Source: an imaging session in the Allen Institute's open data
# A still picture that lasts in the visual cortex of a running mouse

A motionless pattern might be expected to excite visual cortex briefly and then drop out of its activity. In this mouse, which ran almost without pause, it did not. More than a quarter of nearly 4,000 neurons stayed active for at least one of four stationary gratings, and almost half of those built up over a second or more. They signalled where the black and white bars lay, so that swapping black for white recruited a different set of cells. Beneath this lasting image the population carried a faint negative of the previous one. With vertical bars, it sometimes flipped to the opposite pattern as the mouse slowed, while nothing on the screen moved.

## The circuit and the experiment

Primary visual cortex (V1) receives the eye's signals through the thalamus, mainly in layer 4, and passes them up to layers 2 and 3. Textbooks divide its orientation-selective neurons into two kinds. Simple cells need light and dark bars in particular places. Complex cells respond to the right orientation wherever the bars fall.

The mouse was a female aged four and a half months, carrying the calcium indicator jGCaMP8s in the cell bodies of both excitatory and inhibitory neurons. She was head-fixed on a running disc under a two-photon microscope. Eight planes, each 400 µm square and from 40 to 320 µm deep, were imaged 9.5 times a second. They held 3,983 distinct cells and probably ran from layer 1 at least into layer 4. Activity is given as the percentage change in fluorescence (ΔF/F).

The session was the opening stage of training on a change-detection task (Groblewski et al., 2020, PMC7324787). After five minutes of grey screen, a stationary grating appeared. For fifteen minutes it turned by 90° every 6 to 12 seconds, with no blank between patterns, and each of the 119 turns brought a free drop of water. Five more minutes of grey and ten showings of a 30-second film followed.

There were four gratings, labelled 0°, 90°, 180° and 270°. From the published design and the usual convention, I take them to be a vertical pair and a horizontal pair, each consisting of a pattern (A) and its black-for-white negative (B).

The mouse ran for 91% of the session, at a median of 32 cm/s, and soon stopped licking for most of the water. She licked within three seconds of 23 of the first 30 drops but only 12 of the next 88. This is an untrained cortex in a very active animal.

## 1. Four gratings recruit four groups of cells

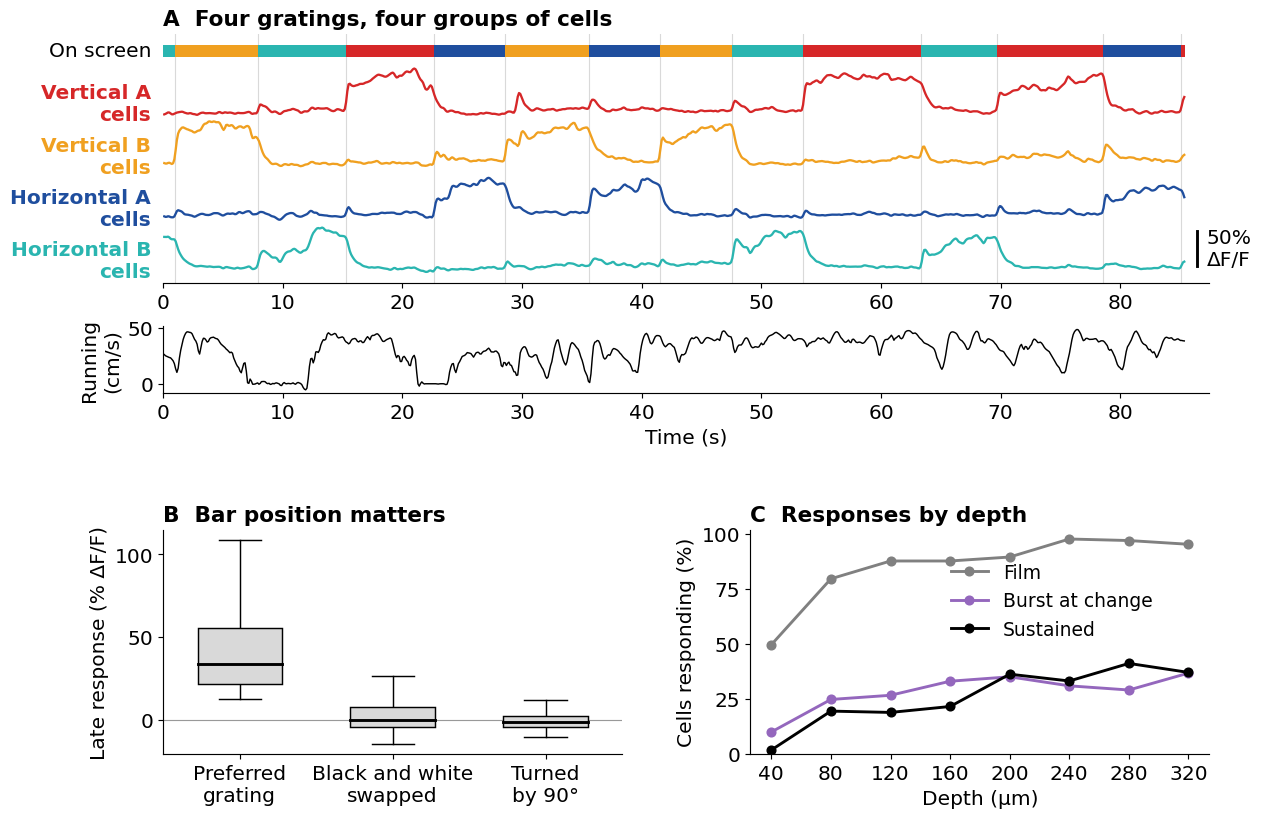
Each change set off a burst that began within about a tenth of a second, and 30% of cells burst strongly for at least one grating. Long afterwards, at 3.5 to 5.5 seconds, 1,128 cells (28%) were still reliably more than 15% ΔF/F above their grey-screen level for at least one grating. I call these sustained cells. Any single grating held 6 to 11% of the population in this way. Only half of the sustained cells were also strong bursters.

Sustained cells formed four groups that took turns as the screen changed (panel A). On trials not used to choose them, they averaged 44% ΔF/F to their preferred grating, 3% to its negative and −1% to the other orientation (panel B). Swapping black and white thus removed almost as much of the response as turning the bars. About nine cells in ten lost more than half their response, and only one in ten kept it in the manner of a complex cell.

The preference belonged to individual neurons. The tissue surrounding a cell showed only 2% of that cell's difference between a grating and its negative. Neighbouring horizontal cells shared a preference about half the time, as chance predicts.

Depth mattered (panel C). Only 2 of 121 cells at 40 µm were sustained, against 20% of cells at 80 to 160 µm and 37% at 200 to 320 µm. The step remained among cells with similar noise. Bursting differed much less between the last two zones, at 28% and 33%.

The likely source is the simple-cell arrangement, in which inputs signalling light and dark are laid out side by side. Steady thalamic drive to such cells would explain both the dependence on bar position and the enrichment towards the input layer. Complex cells may be undercounted, because a still pattern may not hold their activity.

## 2. Almost half of the sustained cells build up slowly

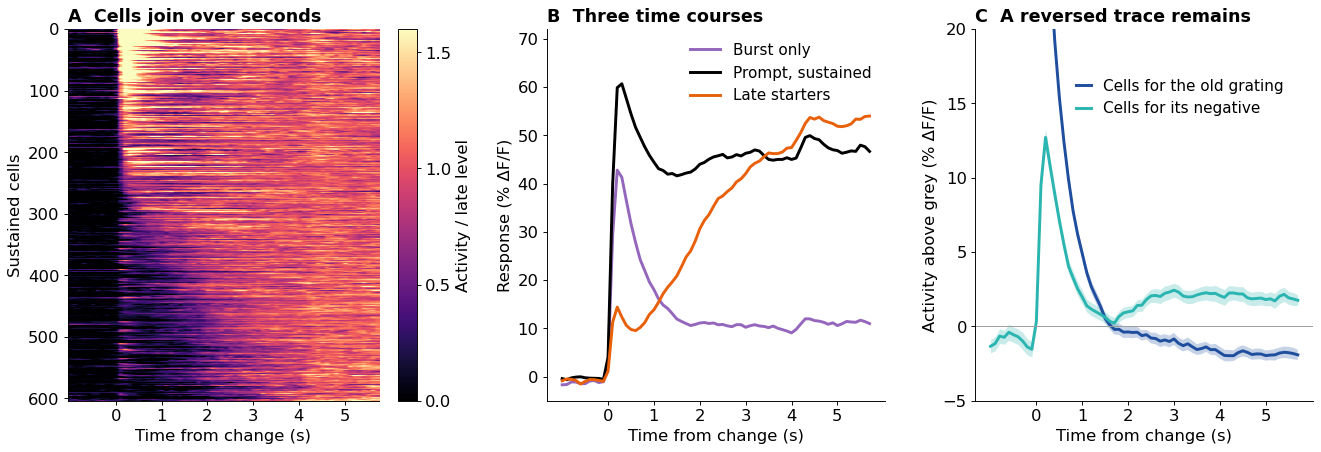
Averaged over all cells, the response looked like ordinary adaptation. It peaked at 10% ΔF/F above grey, fell to 1% by 1.6 seconds and recovered to 3% by five seconds. That average hid a change in which cells were active (panel A, showing a subset, and panel B).

Some 627 cells burst and then largely subsided. Another 525 responded promptly and stayed on. A further 504, or 45% of the sustained cells, needed at least a second to reach and hold half their eventual level, with a median of 2.1 seconds. About a third of these touched that level briefly at first and fell back. On independent trials the late starters climbed from 11% ΔF/F in the second half-second to 51% at around 4.5 seconds. Each cell had a typical delay, which correlated at 0.82 between separate sets of trials. On the longest presentations, both kinds of sustained cell were still at about the same level after eight seconds.

The picture therefore stayed distinct. In the first half-second, 969 cells distinguished the two horizontal gratings by more than 15% ΔF/F. After five seconds, 1,122 did. Fluorescence understates a brief burst, however. In firing inferred from the calcium signal, the difference between the two patterns fell to about 40% of its opening size within a second, and then held.

A sluggish indicator cannot explain the whole climb of the late starters, since they lost half their signal about a third of a second after their grating left. It does stretch the climb: their inferred firing at least doubled but had nearly levelled off by 2.5 seconds. Nor does the climb look like anticipation of water. It was specific to one grating, was present in the first eight trials, and was the same with and without licking. It also occurred when the mouse ran throughout.

My guess is that the outgoing pattern holds these cells back, through inhibition between orientations or through adaptation in their inputs, and that this takes seconds to wear off. Delays agreed less well, at about 0.5, between trials that followed different gratings. The very first grating, the only one to follow grey, drove its 154 late starters to 29% ΔF/F within the first second, against 7% on later presentations. That single trial is weak evidence, though. It was novel and drove the prompt cells much harder too, and another group of late starters once reached the same level straight after a grating.

## 3. The previous grating leaves a negative trace

When a horizontal grating gave way to a vertical one, cells preferring the negative of the departed grating fired briefly, rising from −1% to 13% ΔF/F (panel C above). Neither the old nor the new pattern was their preferred stimulus. This is what simple cells should do, because removing a bright bar is a local darkening and removing a dark bar is a local brightening.

More surprisingly, a bias in the same direction lasted for seconds. At 3.5 to 5.5 seconds, cells for the departed grating sat 1.8% below their grey level, while cells for its negative sat 2.0% above theirs. The gap was about a tenth of a direct response. Vertical gratings left a similar gap of 3.1 points. Both gaps exceeded shuffled trials (p < 0.001), allowing for running speed and time in the session, and both were present in uncorrected fluorescence.

Small as it was in each cell, the trace was clear in the population. Activity at that late time identified which horizontal grating had come before on 55 of 59 held-out trials, and which vertical grating on 50 of 59. Chance was about 30.

This resembles a negative afterimage. Retina that has adapted to a bright bar signals relative darkness when the bar goes, and V1 would read that as a weak grating of opposite contrast. Fatigue of the recently active cortical cells could also produce the late gap, and this session cannot divide the effect between the two. Either way, V1 was representing the current scene with a little of the previous scene subtracted.

## 4. With vertical bars, the population flips between opposite patterns

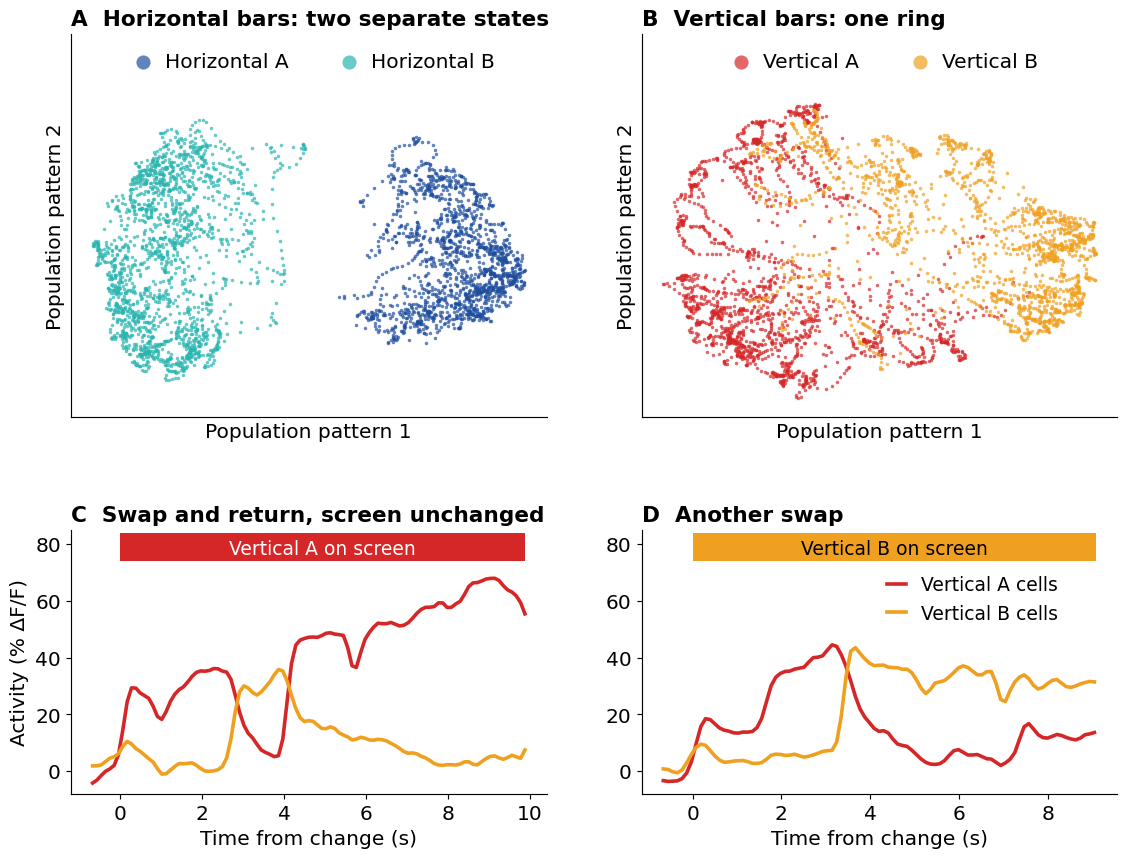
Each dot in panels A and B is one moment of population activity, placed so that similar patterns lie close together. The two horizontal gratings produced two separate states. The two vertical gratings produced a continuous ring, with each grating favouring one side but straying well into the other.

The straying was often abrupt. In mid-presentation, one vertical group would fall as its opposite rose, within a few tenths of a second (panels C and D). There were 28 such swaps in 23 of the 59 vertical presentations, against 2 in the 59 horizontal ones. Once the burst had passed, the group for the wrong grating was the more active for 16% of the time with vertical bars and 0.3% with horizontal bars.

Swaps were tied to changes of pace. Those towards the wrong group came as the mouse slowed, on average from 25 to 8 cm/s over two seconds, and those back came as she sped up. The wrong vertical group led for 23% of the time below 20 cm/s but only 4% above 35 cm/s.

The whole depth of the imaged cortex moved together. Upper and lower planes, taken separately, agreed on the position around the ring to a median of 5° out of 360°. Movement of the brain under the microscope is a poor explanation, since the intermingled horizontal cells barely changed during swaps.

The probable cause is a shift of gaze when the mouse breaks stride. Head-fixed mice make rapid eye movements of 10° to 20°, mainly horizontally and together with attempts to turn the head (Meyer et al., 2020, PMC7284311). A sideways shift slides vertical bars across the retina, and a shift of one bar width exchanges black for white. The same shift leaves horizontal bars unchanged. A ring is also the expected shape, because sliding a repeating pattern eventually restores it.

This remains an inference, as no eye record was available. One test gave no support: position on the ring at the end of a vertical presentation did not reliably predict position in the next one, about nine seconds later. The correlations were 0.24 for the same grating and 0.04 for its negative, although the eyes could well have moved in between. If the reading is right, much of what looks like unreliability in these cells is an accurate report of a shifted retinal image.

## 5. The sustained response doubles during running

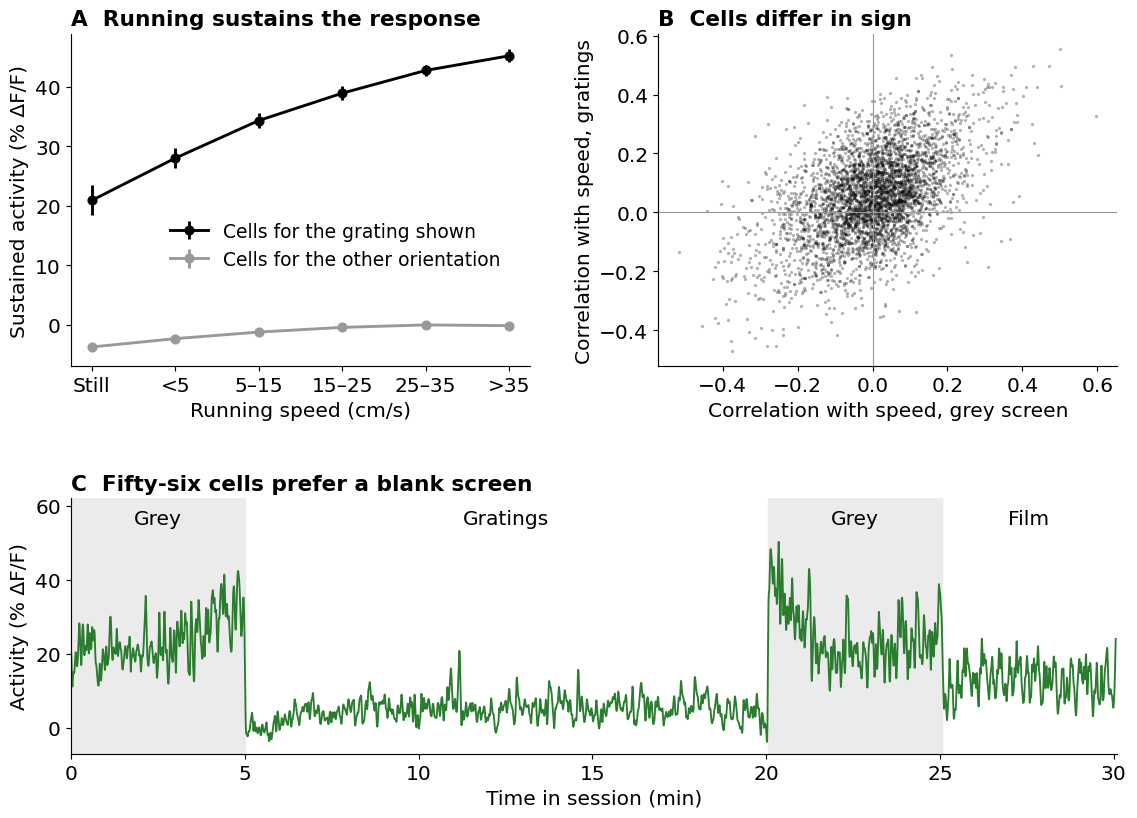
Sustained cells viewing their preferred grating gave 21% ΔF/F when the mouse stood still and 45% when she ran faster than 35 cm/s, with a smooth rise between (panel A). The response also doubled with horizontal bars alone, so swaps do not explain it. Cells for the other orientation gained only 4 points. Running therefore mostly amplified cells that already had visual drive. Stillness was scarce, with only 22 usable seconds, but the effect held within single presentations. Of 33 that contained both near-stops and brisk running, 28 showed more activity during running.

Individual cells differed widely. Among sustained horizontal cells, 43% more than doubled their response between near-stops and brisk running, while 7% were reliably suppressed by speed. Across the whole population during gratings, 32% of cells rose with speed and 12% fell, where chance would give about 1% in total. On the grey screen the two signs were balanced, at 17% and 18%, but there the mouse rarely slowed. At speeds above 15 cm/s they were balanced during gratings too, at 10% and 9%, so the difference may owe more to her pauses than to the screen.

A cell's relation to speed was a stable trait, correlating at 0.76 between the two halves of the grating period. It carried over only partly to the grey screen, at 0.50 (panel B).

Electrical recordings have shown that running shifts V1 neurons from transient to sustained responses on a sub-second scale (Horrocks et al., 2024, PMC11289260). This session suggests that the same support extends over many seconds. Arousal acting on thalamus and cortex is the usual explanation. Running might also jiggle the eye and so keep refreshing the image. Either way, a resting mouse would probably show a much weaker version of the lasting picture described here.

## 6. The burst wanes over minutes while the sustained signal holds

Between the first and last 30 changes, the burst averaged over all cells shrank by about a quarter, from 7.6% to 5.6% ΔF/F. The decline survived allowance for running and licking. It was only about a tenth in strongly bursting cells viewing their preferred grating. The sustained groups did not weaken, giving 41% early and 42% late. A plausible reading is that a broad alerting response to the change, or to the water that came with it, habituates, while drive from the pattern itself persists.

The steady total concealed some turnover. Among sustained horizontal cells, 10% reliably grew and 16% reliably shrank over the fifteen minutes. The focal plane moved by less than 1 µm, and the resting brightness of these cells changed by only about 1%. Plasticity is possible, but in cells this sensitive to bar position a slow vertical drift of gaze would do the same.

Drinking left little mark. The preferred burst differed by −2 ± 5% of its size between trials with and without licking, and the sustained response by 4 ± 6%. About 7% of cells had some relation to licking beyond that explained by stimulus and speed, but only eight had a correlation stronger than 0.2. Because water always came about 0.13 seconds after a change, a response to its delivery cannot be separated from the visual burst.

## 7. Few cells respond to nothing, and some prefer nothing on the screen

Judged by the gratings alone, 56% of cells had no strong response. Yet 86% of those cells responded repeatably to some moment of the film, as did 89% of all cells. The latter figure was still 84% after discounting signals shared with surrounding tissue and the rest of the plane. The film offers many more chances to respond, so most apparent silence probably reflects how little of a cell's possible preferences four gratings can test.

Only 308 cells (8%) had no strong response to anything shown, and fewer than 1% showed no statistical trace of a response. The weak responders made up 48% of cells at 40 µm but 2% at 240 µm and below. Faint signals may explain part of that gap, although 31% of even the brighter half at 40 µm were weak. Most weak responders were capable of activity, with 78% producing at least one large calcium transient. Layer 1 is known to contain inhibitory neurons that receive much of their input from distant brain areas, which would fit their loose relation to the screen.

Finally, 56 cells (1.4%) were clearly more active during both grey periods than late in any grating (panel C above). They averaged 24% ΔF/F on grey, 5% during gratings and 13% during the film. They shut down within about a second of the first grating, stayed low for fifteen minutes and returned as soon as the grey did. Such cells, suppressed by contrast, are a known small class, and inhibitory neurons containing the peptide VIP are a major source of them in V1 (Millman et al., 2020, PMC7591255). Their identity here is unknown. VIP cells are typically excited by running, and these cells gave 27% ΔF/F during brisk running on the second grey screen against 16% in near-stops, but those near-stops totalled only ten seconds.

## What this session adds

In one running mouse, before she had learned the task, V1 marked each change with a burst and then built a lasting representation of where the light and dark bars lay, partly from different cells. That representation varied with running speed, with the preceding picture and, probably, with where the eyes pointed. The sizes and timings are measurements from this single session. The retinal afterimage, the suppression of late starters and the eye movements are explanations still to be tested. A grey gap between gratings and eye tracking would test the last two, while locating the afterimage would need recordings from the retina or thalamus.

